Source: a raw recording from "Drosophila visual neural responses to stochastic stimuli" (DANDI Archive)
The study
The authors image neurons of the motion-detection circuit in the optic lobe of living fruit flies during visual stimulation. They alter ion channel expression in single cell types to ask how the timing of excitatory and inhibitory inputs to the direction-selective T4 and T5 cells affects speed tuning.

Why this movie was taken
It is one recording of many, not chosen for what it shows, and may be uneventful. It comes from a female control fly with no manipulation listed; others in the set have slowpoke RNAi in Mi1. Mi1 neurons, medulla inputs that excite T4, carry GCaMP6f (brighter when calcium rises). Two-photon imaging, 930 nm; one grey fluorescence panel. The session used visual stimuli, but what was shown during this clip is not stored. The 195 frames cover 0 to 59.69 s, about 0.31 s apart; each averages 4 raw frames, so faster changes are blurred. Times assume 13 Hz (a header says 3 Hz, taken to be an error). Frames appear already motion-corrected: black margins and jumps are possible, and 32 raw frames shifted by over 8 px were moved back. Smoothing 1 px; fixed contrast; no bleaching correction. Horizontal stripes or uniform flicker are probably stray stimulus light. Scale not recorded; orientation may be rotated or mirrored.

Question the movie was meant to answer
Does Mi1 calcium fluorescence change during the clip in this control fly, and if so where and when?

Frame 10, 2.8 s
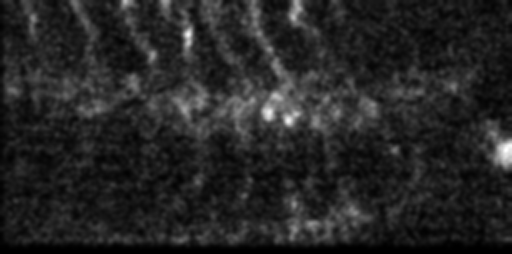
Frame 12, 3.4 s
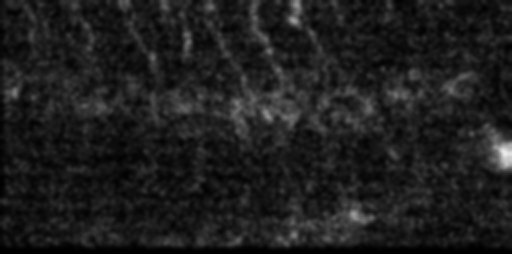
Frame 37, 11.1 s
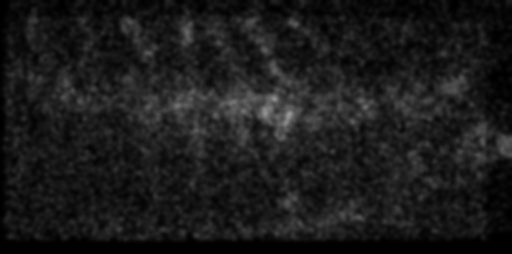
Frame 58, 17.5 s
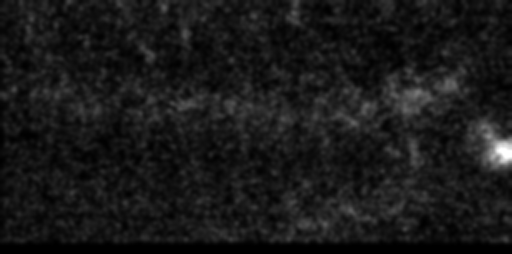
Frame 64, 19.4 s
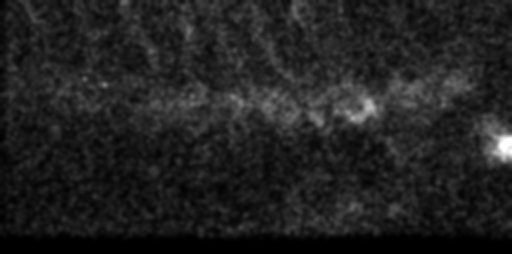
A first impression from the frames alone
Mi1, an ON cell, is dimmer when stray stimulus light is detectable and brighter when it is not. Seen: the band falls within about 1-2 s of each of six stripe onsets (2.5, 12.6, 22.5, 32.6, 42.8, 52.9 s) and recovers after each end; my earlier measurement put the main cluster about 45% brighter without stripes. Established: Mi1 depolarises to light increments. Inference: if stripes meant a brighter scene, the sign would be opposite to expectation. The stripe-free epoch could be a uniform bright screen whose light leaves no visible stripes, the patterned epoch could lower mean calcium through surround inhibition or contrast adaptation, or the brain could move with the stimulus. The stripes do not give luminance, so the paradox may be only apparent.

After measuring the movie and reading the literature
Some fly visual cells dim during striped epochs
In one control fly, a central group of motion-circuit input cells lost about half its calcium-indicator glow in each of six 10-second cycles while faint stray-light stripes were visible, but other parts of the same image did not follow it, brain movement is not excluded, and the stripes cannot show whether the scene was bright or dark.

The tests that would settle the cause could not be run: there is no stimulus trace, no calcium-insensitive channel and no z-stack. What follows separates what is seen from what is inferred.

Mi1 cells carry light-increment signals to the T4 motion detectors. In this one control fly, a central group of Mi1 arbors brightens and dims with a 10.05 s cycle. Faint stripes, probably stray projector light, fill about half of each cycle. The central cluster is 53% lower in striped epochs, in 6 of 6 cycles without overlap (p=0.002). Half the fall occurs in 1-2 s and recovery starts within about 1 s of stripe offset. A phase-randomised test, which is weak for a periodic signal, gave p=0.32.

The first reader's wording, that the band as a whole dims, is too broad. The far right falls in 4 of 6 cycles, the left rises in 5 of 6, and the deeper layer rises in 5 of 6. Peak time shifts from right to centre.

Movement is the main rival. The black margins left by motion correction are wider in stripe-free epochs, though not in cycles 4-5. The deeper layer's opposite sign is what a tilt would give, since one Mi1 cell joins both layers. A blob at the right edge and a dark patch at upper right also dim in all six cycles, by 19% and 13%. Against movement, texture in the cluster is nearly the same in both epochs with no in-plane shift, and frames matched for displacement still differ about twofold, some bins being very small. I put calcium at about 65% as the main cause in the cluster.

A second fly, with slowpoke RNAi in Mi1, shows the same stripe cycle; five of six regions dim in all six cycles, by 13-25%, and the sixth in four. Four other movies lack reliable stripes and cannot test the sign.

Could data handling produce it? Averaging four frames weakens stripes and hides fast responses, but cannot make a 10 s cycle in brightness. A single optical plane, with motion correction in-plane only, could turn z-motion into brightness. The clip is 60 s, about 7% of the session, so only six cycles are counted; times rest on the assumed 13 Hz.

The supposed paradox, an ON cell dimmer in the light, does not follow. The stripes report how light was modulated, at roughly 180 Hz if scanning is continuous, not how much there was. Full-field light holds Mi1 at a plateau in print (PMC13211874), so a brighter, stripe-free screen is an ordinary explanation. Contrast normalisation is known for Mi1 as a smaller step response.

The source paper could not be read. This is a sound but ordinary stimulus-locked signal with an unknown stimulus.

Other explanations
1. Stimulus-locked axial motion or tilt: about 30% as main cause, more likely as a contributor. For: lower layer brightens (5/6) while the band above dims, peak 3.1 s against 8.5 s in one apparent column; peaks move across x; bottom margin wider stripe-free (p=0.013; cycles 1-3 and 6, not 4-5); blob dims 6/6; 1 px residual shift in lower layer and descending neurites. Against: texture kept, zero shift in the cluster, margins explain 6% of variance and regressing them out leaves -45%, within-epoch correlation -0.16 to 0.02, dimming persists in cycles 4-5. In-plane margins do not measure z, so this is not excluded.
Within the calcium account (not decidable without the stimulus file): 
2. Stripe-free epoch is the brighter screen: about 50%; fits a sustained Mi1 plateau. 
3. Inhibition or contrast normalisation in patterned epochs: about 25%; known normalisation concerns evoked amplitude. 
4. Local or moving stimulus giving column-dependent phases: about 25%; fits the left-right sequence, not the lower layer.
5. Stray light, bleaching or display scaling: rejected for the cluster; it reverses every cycle, saturation 0.02% of pixels, and the subtraction background is flat.

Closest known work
Nearest opened: PMC13211874 (passages): Mi1 GCaMP6f gives a transient then a sustained plateau to full-field light and returns to baseline at light off; C2 feedback reduces Mi1 gain. Same: Mi1 level follows seconds-long epochs. Differs: known luminance, no striped epoch. Left as new: only the sign relative to visible stripes, whose visual meaning is unknown, and the mixed phases across columns and layers, which movement could cause.
PMC10256145 (passages): surround pattern suppresses Mi1/Tm3 step responses (contrast normalisation, citing Drews et al. 2020). Differs: amplitude of a central step response in M10, not mean level.
PMC10213501 (review, passages): Mi1 is ON-selective with little or no surround, which weakens rival 3.
PMC7003801 and PMC6961141 (latter id recalled): not in the open collection. PMC8371135 (passages): T5 inputs, not a match.

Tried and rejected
Phase-randomised surrogates gave p=0.32 for the cluster: they keep the 10 s amplitude and so test mainly phase; exact permutation of 12 epochs was used instead, and the unfavourable value is reported. A quiet-frame filter left no usable frames, replaced by displacement-matched bins. First registration attempt failed on a library argument. A search for stripes at any frequency in all movies found a reliable cycle only in the main movie and rec_15982162. Most literature searches returned irrelevant papers.

